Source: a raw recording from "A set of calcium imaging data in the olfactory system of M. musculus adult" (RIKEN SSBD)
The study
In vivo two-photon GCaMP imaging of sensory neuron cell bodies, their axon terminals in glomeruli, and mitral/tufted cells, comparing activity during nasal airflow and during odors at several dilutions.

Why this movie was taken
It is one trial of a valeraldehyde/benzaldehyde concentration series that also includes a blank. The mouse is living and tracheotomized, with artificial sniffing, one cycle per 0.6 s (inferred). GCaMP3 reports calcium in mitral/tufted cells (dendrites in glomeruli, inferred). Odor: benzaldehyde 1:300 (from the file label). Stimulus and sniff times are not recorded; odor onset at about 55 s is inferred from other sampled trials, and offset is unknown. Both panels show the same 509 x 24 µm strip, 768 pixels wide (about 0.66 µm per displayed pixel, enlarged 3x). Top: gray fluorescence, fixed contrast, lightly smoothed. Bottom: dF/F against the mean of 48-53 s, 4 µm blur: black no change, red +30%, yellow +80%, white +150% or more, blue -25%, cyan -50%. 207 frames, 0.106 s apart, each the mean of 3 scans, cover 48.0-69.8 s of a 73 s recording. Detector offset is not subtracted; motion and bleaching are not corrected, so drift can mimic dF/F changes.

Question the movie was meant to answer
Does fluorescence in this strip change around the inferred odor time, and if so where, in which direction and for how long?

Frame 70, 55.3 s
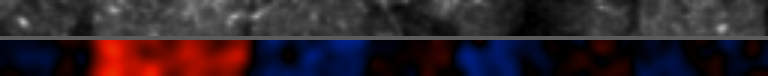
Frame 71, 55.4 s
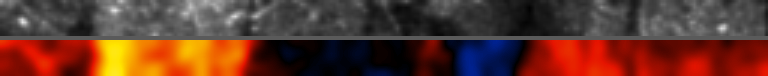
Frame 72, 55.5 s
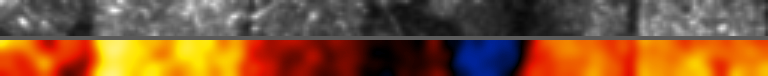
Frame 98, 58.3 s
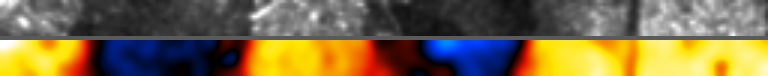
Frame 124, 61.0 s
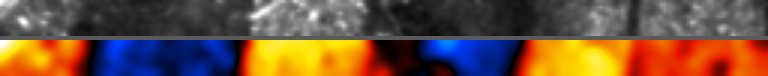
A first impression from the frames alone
The first glomerulus to respond collapses within about 2 s while neighbours stay excited, then stays suppressed for about 9 s. Seen: the leader responds first at 55.3 s, passes +100% near 55.9 s, crosses baseline near 58.0 s and stays about 13-15% low with little rhythm, while adjoining patches remain near +100%. Suppression continues past the probable odor offset near 61.0-61.8 s and reverses only by 67-68 s. Odor offset, bleaching or field motion cannot give this pattern. Inference: a high-affinity glomerulus enters depolarization block or strong adaptation of its sensory axons, or recruits lasting presynaptic or periglomerular inhibition. The notes report the same collapse with longer suppression at 1:100, which favours a dose-dependent process.

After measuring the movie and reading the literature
First-responding smell unit goes quiet during the odor
In one mouse smelling strong benzaldehyde, the first patch of the olfactory bulb to light up switched off within about two and a half seconds and lost its sniff rhythm for many seconds while most active neighbours kept responding, which resembles the known strong adaptation of smell inputs at high doses.

What is untested comes first. No sensory terminals, drugs, electrical recordings or low benzaldehyde doses were available, so the mechanism is inferred. One prediction failed: responding early does not predict collapse. Across 17 excited patch-trials in one mouse, onset and loss of response were uncorrelated (rho -0.01), and larger responses collapsed less.

What is seen is clear. Several glomerulus-like patches of mitral/tufted dendrites respond to benzaldehyde 1:300. The leader brightens first, by about half a displayed frame, peaks near 55.9 s, crosses baseline at 58.2 s and stays low until 66.8 s. The four other excited patches average above +1 during 58.5-60.9 s. The leader's sniff rhythm falls about tenfold and later returns. The reported 13-15% depth depends on detector offset; the gray panel gives about 25%.

The collapse covers the patch, with at most 0.3 px lateral shift, no display floor and later reversal. A small axial change cannot be fully excluded. It repeats in 1 of 1 other benzaldehyde movie, at 1:100, a little earlier and without recovery by file end. It is absent in the blank and both valeraldehyde trials, where the leader is weakly excited or not excited. In all, 3 of 17 excited patch-trials collapse during odor: the leader twice and another patch, G5, at 1:100. Dose dependence therefore rests on one trial at each of two doses.

The best explanation is withdrawal of sensory drive by adaptation or spike failure of that patch's sensory neurons (about 55%). Supporting it are the loss of airflow rhythm, the shift with dose in two patches, and a fall slower than most odor-off decays. Long inhibition within the glomerulus is a real rival (about 25%), because other patches enter a similar low, weakly rhythmic state after odor. Lateral inhibition is weaker (about 12%): the suppressed patch G3 recovers near odor end at 1:300, but at 1:100 it stays low until 64 s. Block of the mitral/tufted cells is unlikely because calcium drops below baseline.

The probable source paper could not be opened; the file label suggests Fig. 6 or S6. The nearest paper opened, PMC8059884, shows stronger adaptation and weaker inhalation locking of glutamate input at high concentration. Lecoq et al. 2009, as described in PMC4672005, reports peripheral adaptation at high concentration. What may be new is only the complete, rhythm-poor silence during odor and its differing duration at two doses. Imaging sensory terminals in this patch over more doses would decide the mechanism.

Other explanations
1) Long presynaptic or periglomerular inhibition within the glomerulus: about 25%. For: below baseline, patch-bounded, dose-shifted; the similar post-odor low state in other patches fits it as well as sensory adaptation. Against: more than 8 s beyond odor end at 1:100 is long for GABA-B (established knowledge; not tested). PMC8474650 shows bulb output adapting while input is steadier.
2) Lateral inhibition from neighbours as main cause: about 12%. For: G3 is suppressed from odor start at both benzaldehyde doses; G4 stays excited for much of the leader's silence in both. Against: at 1:300 G3 recovers near odor end while the leader stays low about 5 s longer; at valeraldehyde 1:900 G4 stays excited after odor while the leader is near baseline by 63 s. But at 1:100 G3 stays low until 64 s, longer than odor, which weakens the first point.
3) Depolarization block of mitral/tufted cells: about 4%. Calcium should stay high (inference), but it falls below baseline.
4) Movement, focus, bleaching, saturation or display: about 2% as a full explanation. Checked: registration, reversal, repeat, blank, clipping. Local axial movement has no structural channel to exclude it.
5) Odor delivery failing early: contradicted, since four other excited patches stay above +1 on average at 58.5-60.9 s.

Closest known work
Nearest opened: PMC8059884 (passages). Same: higher concentration turns sniff-locked responses into strongly adapting ones with weaker inhalation coupling; its Fig. 5E caption says the most sensitive glomerulus adapts more at high dose while others facilitate; suppressed M/T calcium often goes with reduced glutamate. Differs: glutamate sensor, 2-4 s odors; passages read do not describe an in-odor fall below baseline that lasts many seconds after odor.
Lecoq et al. 2009 (PMC6666444; could not be opened; as described by PMC4672005): strong receptor-neuron adaptation at high concentration, little at lower. Duration and undershoot not checked.
PMC11908152 (opened, passages): non-monotonic M/T glomeruli, commoner when sensitive, attributed to inhibition; differs in being a smaller response, not rapid adaptation.
PMC8474650 (opened, passages): output adapts with steadier input over repeated pulses; differs in protocol.
PMC7198493 (opened, passages): receptor neurons silenced by sustained depolarization, chiefly in OMP knockouts.
PMC4672005 (opened, passages): M/T adaptation resembles lower concentration.
PMC7335155 (opened, passages): odor antagonism in sensory neurons; different phenomenon.
Left as possibly new: completeness and rhythm loss during odor, and recovery time that differs between two doses.

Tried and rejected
Onset rank as predictor of collapse: came out against (rho -0.01, n=17). Response size as predictor: opposite sign (rho 0.53). Silent state unique to the leader: rejected, other patches enter a similar one after odor. Movement: raw fit 1.6 px, high-passed at most 0.3 px. Display floor removing the rhythm: rejected, minimum gray 16. One part of the patch driving the mean: rejected except at the N2 border. Indicator decay alone: rejected. A fixed 13-15% depth: rejected as offset-dependent.
Projection, averaging, excerpting: each frame averages 3 scans, which blurs onset by up to 0.1 s and cannot make a collapse lasting seconds; about 6 frames sample each sniff, enough to show rhythm in other patches. The excerpt stops at 69.8 s, so recovery at 1:100 is unseen. A single optical plane means axial change cannot be fully excluded. dF/F baseline choice does not create the fall, which is visible in gray frames.

